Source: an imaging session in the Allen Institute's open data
# The synapses of one visual cortex neuron appear to give away the mouse's gaze

A mouse watched the same drifting grating more than two thousand times. The synapses on one neuron in its visual cortex did not receive the same message two thousand times. At nearly half of those imaged, the burst of glutamate came a little later with each repeat, for up to a minute or more, and then snapped to a new time. Synapses on dendrites 150 µm apart slid and snapped together, over a range of almost 300 ms.

The likely cause is the eye. These inputs follow the stripes so exactly that what look like creeping gaze and sudden saccades can be read from them, one presentation at a time. The experiment was designed to look for signals of broken temporal expectation, and no clear one appeared. The few inputs that rose when a grating was missing were mostly ones that gratings switch off, and they also rose in long gaps that broke no rhythm.

## The neuron and the experiment

A cortical pyramidal neuron collects thousands of excitatory synapses, from nearby cells, other cortical areas and the thalamus. Its spikes show only the outcome of adding them up. Here the neuron carried a fast fluorescent glutamate sensor, iGluSnFR4f, which reports transmitter arriving at individual synapses (PMC12904790). Each glowing spot therefore tells us about a cell upstream. It does not tell us how much current that synapse delivers.

The neuron lay in the primary visual cortex of a four-month-old male wild-type mouse. Its spiny dendrites suggest a pyramidal cell, probably in the upper layers, although its layer is not documented. Eight stretches of dendrite in the plane of the cell body, presumably its basal branches, carried 84 active input sites, 14 to 110 µm from the cell body. Spots closer than 1 µm count as one site. Signal sizes below are percentages of a site's average brightness.

The mouse was head-fixed on a wheel and had no task. For 27 minutes a full-screen vertical grating appeared for 367 ms, followed by 333 ms of grey. About 6% of gratings came early, came late or were left out. Blocks with 14 drift directions in the same rhythm came before and after. Later blocks showed those directions back to back, then the vertical grating at irregular intervals. One light and one dark stripe together spanned 25° and drifted at 50° per second, so a full cycle took 500 ms.

The inputs were ordinary in the usual respects. Of the 84, 54 distinguished between drift directions, and every direction was the favourite of at least one. Twenty-one responded differently to small patches at different places on the screen. The cell body, which carried a calcium sensor, gave 22 clear transients in the first six minutes and none afterwards. It may have gone quiet, or its signal may have faded, so what follows concerns what the neuron received.

## Nearly half the inputs follow the stripes, and their timing slides together

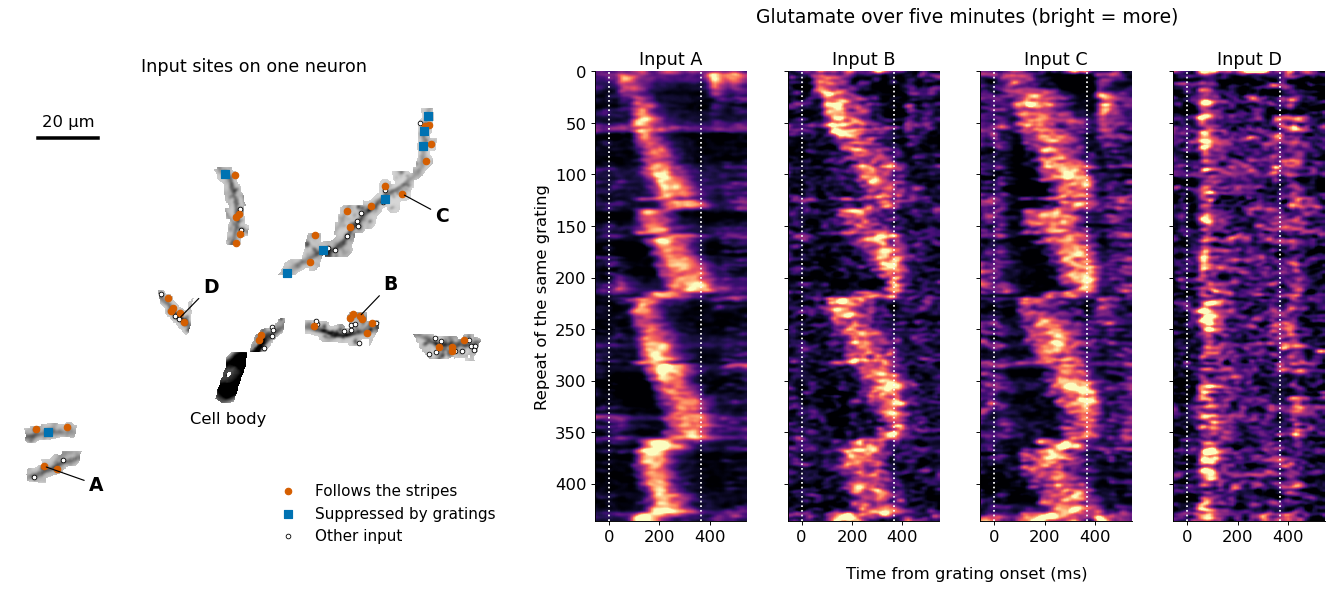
The map shows the input sites. In the four panels beside it, each row is one repeat of the grating, which was on between the dotted lines. Inputs A, B and C sit on different dendrites, yet their bursts trace the same sawtooth. Input D responds to the appearance of the grating and keeps constant time.

Thirty-nine of the 84 inputs (46%) behaved like A, B and C, 28 of them strongly, and they occurred on all eight stretches of dendrite. Sites were found by their activity, which probably favours such inputs. Each released glutamate during one part of the stripe cycle, with a median swing of 53% from trough to peak. Across 2,047 repeats, the timing of the whole pattern wandered over 292 ms, even leaving out the most extreme tenth of repeats.

The wandering was shared. Two separate sets of branches gave the same shift on each repeat, with a correlation of 0.97 and a typical disagreement of 10 ms. Unrelated repeats disagreed by 96 ms. A fixed average response predicted only 4.5% of these inputs' moment-to-moment variation during new repeats. Knowing the shift on the other branches raised this to 21%, and to 59% at the best site. A sizeable part of what looks like synaptic unreliability was thus one variable acting on every imaged branch.

Such inputs probably come from cells with separate light-preferring and dark-preferring regions in their receptive fields, which fire when a stripe lines up with them. Cortical simple cells work this way. So do most relay cells of the mouse visual thalamus, where cells that sum light linearly outnumber the others about nine to one (PMC4811935). This recording cannot tell the two sources apart.

## The slide has the signature of eye movements

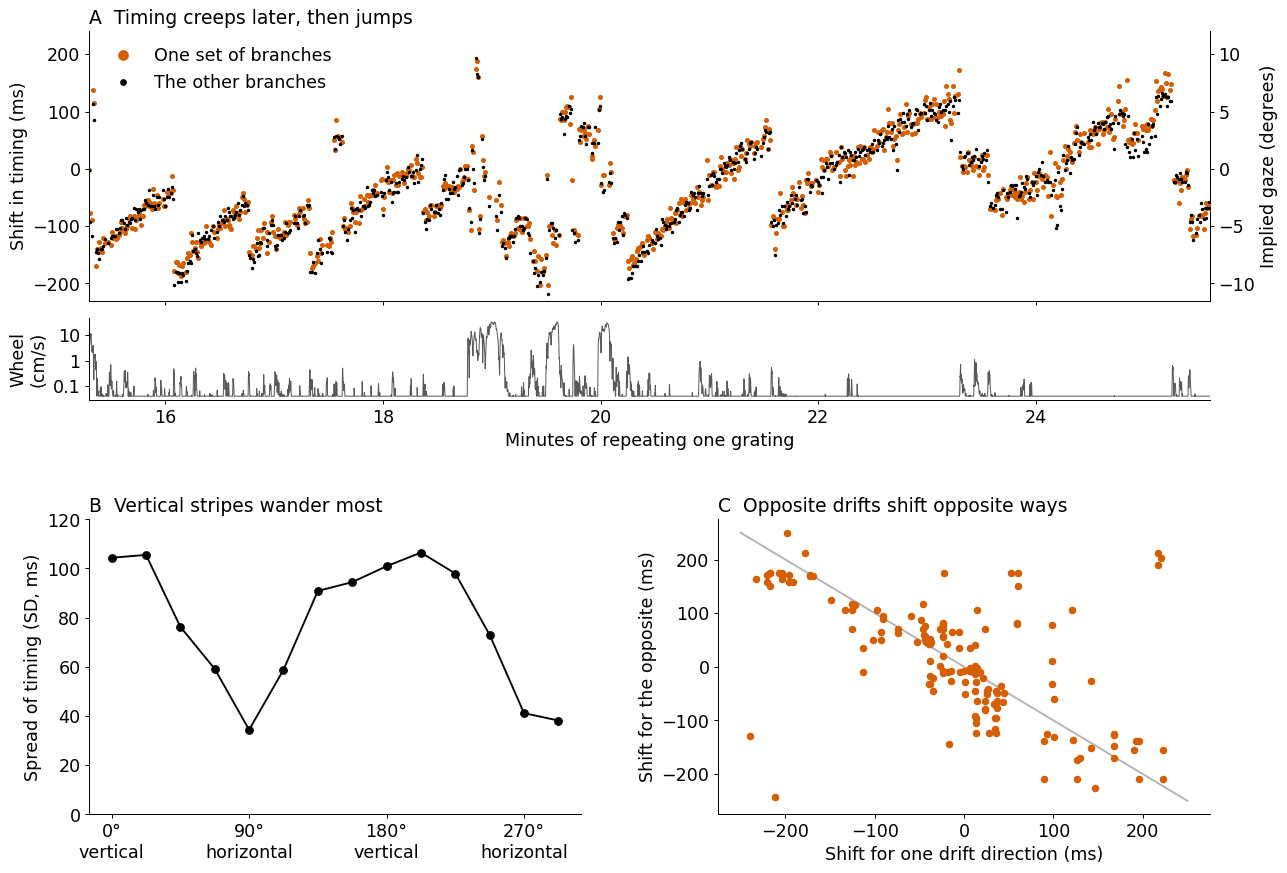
The shift had two components (panel A). One was a slow creep. In 36 of 39 uninterrupted stretches lasting at least ten seconds, the inputs grew steadily later, at a median of 2.1 ms per second. The other was a jump from one repeat to the next. There were 111 jumps in 26 minutes, with a median size of about 130 ms.

Jumps went with body movement. They occurred 17 times a minute while the mouse moved and 2.4 times a minute at rest. Even at rest, 70% coincided with a tiny twitch of the wheel, against 9% of repeats without a jump. About two thirds of the resting jumps went back against the creep.

If the eye turns a little in the direction of drift, every stripe takes longer to reach every receptive field. This explanation makes three predictions that a general slowing of the brain does not, and all three held.

First, the response to the grating's sudden appearance should keep its timing, because the grating appears everywhere at once. Between the earliest and latest fifths of repeats, the stripe-following pattern moved by 250 ms. The initial rise in summed glutamate moved by less than 2 ms. This also rules out a slipping clock.

Second, a sideways eye movement should matter for vertical stripes and little for horizontal ones. Timing had a standard deviation of about 100 ms for vertical gratings and about 40 ms for horizontal gratings, with obliques generally in between (panel B).

Third, a gaze position that delays stripes drifting one way should advance stripes drifting the other way. For near-vertical gratings shown within three seconds of each other, shifts correlated at +0.75 when they drifted the same way and at −0.59 when they drifted opposite ways (panel C).

Movement of the brain under the microscope is a poor rival, since it could not reverse its effect with the direction of drift. Steps in tissue position barely tracked steps in timing, with correlations of about 0.1. Nor was the wheel simply dragging the image along: timing usually held steady between repeats during fast running.

Read as gaze, the inputs say that the eye crept at about 0.1° per second, made saccades of about 7°, and ranged over about 15°. The two sets of branches agreed on its position to half a degree. Because the stripes repeat, saccades beyond 12.5° would be read as smaller ones. From other work, saccades in head-fixed mice are mainly horizontal, average about 12°, and accompany attempts to turn the head (PMC7284311), which would explain the twitches. No eye recording was available, so the eye's role is a strong inference.

The creep ran with the stripes, like the optokinetic reflex by which eyes follow a moving scene. But when their direction changed from one grating to the next, the inferred gaze still crept the same way in 15 of 18 still periods, at about 0.07° per second, even before the repeated grating began. The resting eye probably drifts largely of its own accord.

## The inputs do not agree on where a vertical stripe should be

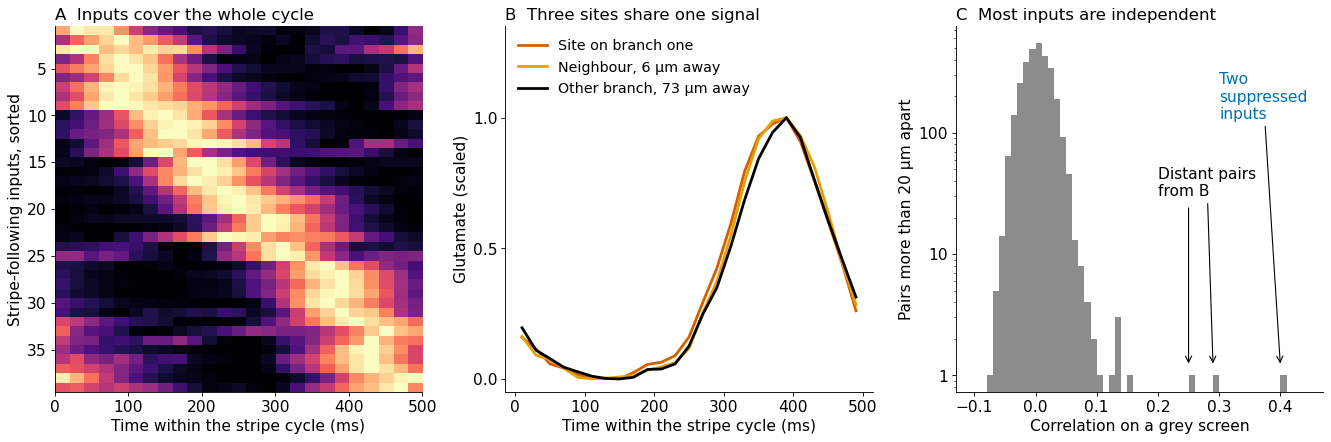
If this neuron were assembled from inputs with matching receptive fields, they would peak together as a stripe passed. For the vertical grating their peaks instead covered the whole cycle (panel A). On a scale where 1 means identical timing and 0 means no net preference, the 39 inputs scored 0.04. Added together, they kept only 28% of the modulation they would have had in unison, about the same as the 26% expected from random timing.

Neighbours were no more alike than distant sites. On average, pairs 3 to 10 µm apart on one branch had unrelated timing. Only the nine pairs closer than 3 µm were similar as a group, and those may share light or spilled glutamate.

Horizontal stripes brought the same inputs closer to agreement. Their sum kept 47% of its possible modulation for one drift direction and 63% for the other, against about 35% for vertical stripes in the same blocks. This is only suggestive: 14 directions were tried, a few bright sites weigh heavily, and back-to-back gratings gave a smaller difference (56 against 47%).

Pooling inputs that prefer different stripe positions is the classic way to build a complex cell, one that responds to a pattern wherever its stripes fall. But a simple cell, built from receptive fields in a row, also receives scattered timing when stripes lie across that row. The scatter therefore does not identify this neuron's type. A roughly horizontal row would fit, but that is a guess.

## Without a stimulus the inputs are nearly independent, with a few exceptions

During the grating, inputs on different branches that preferred the same part of the cycle correlated at +0.22, and those preferring opposite parts at −0.18. In the longer grey pauses, two minutes in all with the mouse at rest, this structure almost vanished. The average correlation between branches was 0.003.

A faint trace remained. Inputs with the same preferred timing correlated at 0.017 on grey, and opposite ones at zero, a relation that exceeded shuffled pairings (p < 0.001). The upstream cells that see the same stripe therefore share a little activity when there is no stripe. They may have common sources, or be wired to each other, as similarly responding cortical cells tend to be (PMC11981947). Measurement noise makes all these correlations underestimates.

Against that background, three of 3,041 pairs more than 20 µm apart stood out, with correlations above 0.2 (panel C). Two belonged to one trio: two neighbouring sites on one dendrite and a third about 70 µm away on another. The three peaked within 5 ms of each other in the stripe cycle (panel B) and had nearly the same direction tuning, with correlations of 0.89 to 0.94. On grey, the distant site fluctuated with the other two at 0.25 and 0.29, and allowing for tissue movement hardly changed this.

The simplest reading is that one upstream cell contacts this neuron on two different dendrites. The third pair, two sites 26 µm apart on one dendrite, correlated at 0.40 and may also share an axon. Only anatomy could confirm either case.

## A grating takes away almost as much glutamate as it adds

Compared with the gap before it, the repeated grating raised the signal by more than 5% at 27 sites, with a median of 16%, and lowered it by more than 5% at 22, with a median of 13%. Summed over all sites, the signal during the grating averaged only 2% above that gap, and about 1% above the longer grey pauses. Within a presentation, though, it surged by 6% at onset and, led by a few bright sites, swung by about 11% as stripes passed.

Many of the reductions were in stripe-following inputs caught in the wrong half of their cycle. Eight inputs, about one in ten, were suppressed by gratings in general, although one also followed the stripes strongly. They fell below their grey-screen level for at least 13 of the 14 directions, by a median of 14%. Six of them lay on one long dendrite that carried 26 of the 84 sites, though two of those six are the pair that may share an axon.

These are excitatory synapses, so the cells behind them are probably active on a blank screen and quieted by contrast. Cells of that kind are known in retina, thalamus and cortex. Their average kinetics here were lopsided. Suppression was half complete about 70 ms after a grating appeared, but recovery was only half complete 350 ms after it ended. Inhibition that outlasts the stimulus somewhere upstream would produce this. The sensor is unlikely to be the cause, since it followed much faster rises at other sites.

## A missing grating lets the suppressed inputs finish recovering

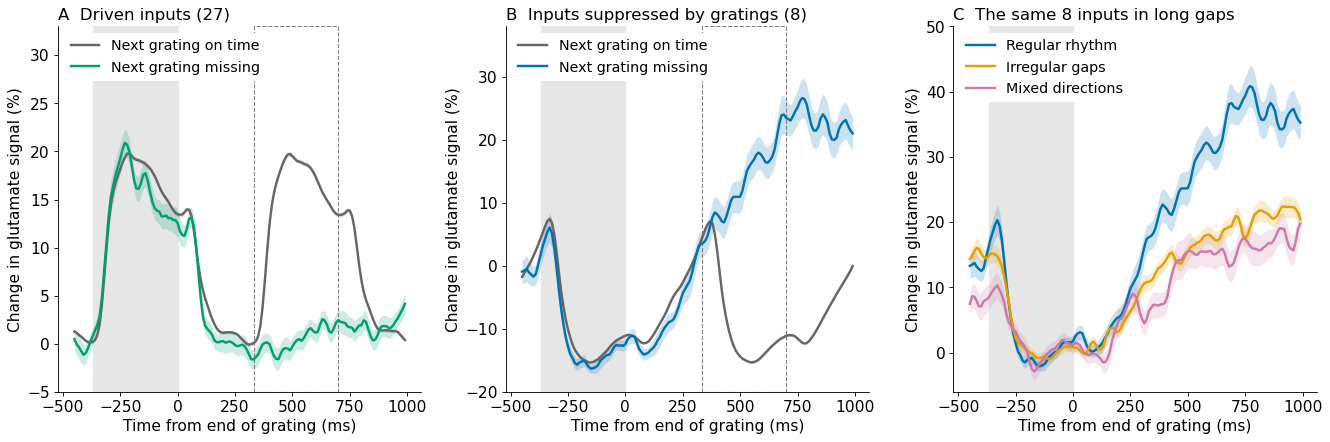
In these plots the shaded band is a grating and the dashed box marks when the next one was due. On 60 recorded occasions it was omitted or delayed, leaving a second of grey. The driven inputs did nothing at the expected moment: their signal changed by 0.2 ± 0.8% (panel A; ± gives the standard error).

The suppressed inputs rose to a level they never reached, on average, in the ordinary rhythm (panel B). Only seven of the 84 sites rose reliably after the missed onset, and five of them belonged to this group. This looks like a signal that something is missing. But the rise began well before the grating was due and passed smoothly through that moment. Ordinarily the next grating simply cuts it short.

Its timing was much the same without a rhythm to predict (panel C). Half recovery took 350 ms in the regular block, with a 95% range of 300 to 425 ms. It took 310 ms, with a range of 280 to 360 ms, when the gaps were irregular. Slow release from suppression is enough to give this neuron an input that grows with time since the last stimulus. Studies of cortical cell activity have likewise found ramps that run uninterrupted through omissions (PMC12094227) and reflect relaxation from the previous stimulus (PMC13496207).

One result goes against this plain reading. The rise was larger in the regular block, at 37%, than with irregular gaps (21%) or mixed directions (16%). Rhythm alone cannot explain this, because the mixed directions kept the same beat. Three sites supplied most of the excess, including the pair that may share an axon. That pair's rise grew about fivefold over a quarter of an hour and then halved, which could reflect learning, arousal or a drifting focal plane. The blocks also came at different times and differed in running. An effect of expectation on the size of the rise, at a few synapses, remains possible.

## The previous grating matters for about a second, and repetition hardly at all

After a gap of about a second, the driven inputs reached a higher level early in the next response, by 5.1 ± 1.0 percentage points on a usual response of 14, after allowing for the inferred gaze. Most of this, 3.8 points, was already present before the grating appeared, because these inputs dip after each grating and then recover. The step added by the grating itself was not reliably larger (1.2 ± 1.1 points). Long gaps raised the level similarly, by 3.8 ± 1.4 points, in the irregular block, where they were common. A grating that came 200 ms early, equally rare in the regular block, gave no gain (−0.5 ± 1.4). Recovery from adaptation explains this pattern better than surprise does.

Over the longer run the inputs barely tired. With the shifting timing and a 20% fall in brightness taken into account, their stripe-following modulation in the last five minutes of the regular block was 94% of that in the first five. The first 40 or so repeats were not captured, so a rapid initial drop could have been missed. Running had no consistent effect on this modulation, lowering it by about 2% in one block and raising it by about 15% in another.

## What this neuron was told

This is one neuron in one mouse, seen through a small sample of its more active synapses. That sample carried at least three kinds of message: a brief announcement that something had appeared, a precise and durable report of where the stripes lay, and a slowly growing report that the screen was blank. None needs a prediction to explain its timing. The large changes from one repeat to the next seem to have come from the animal itself, whose moving eye kept turning an identical stimulus on the screen into a different one on the retina.

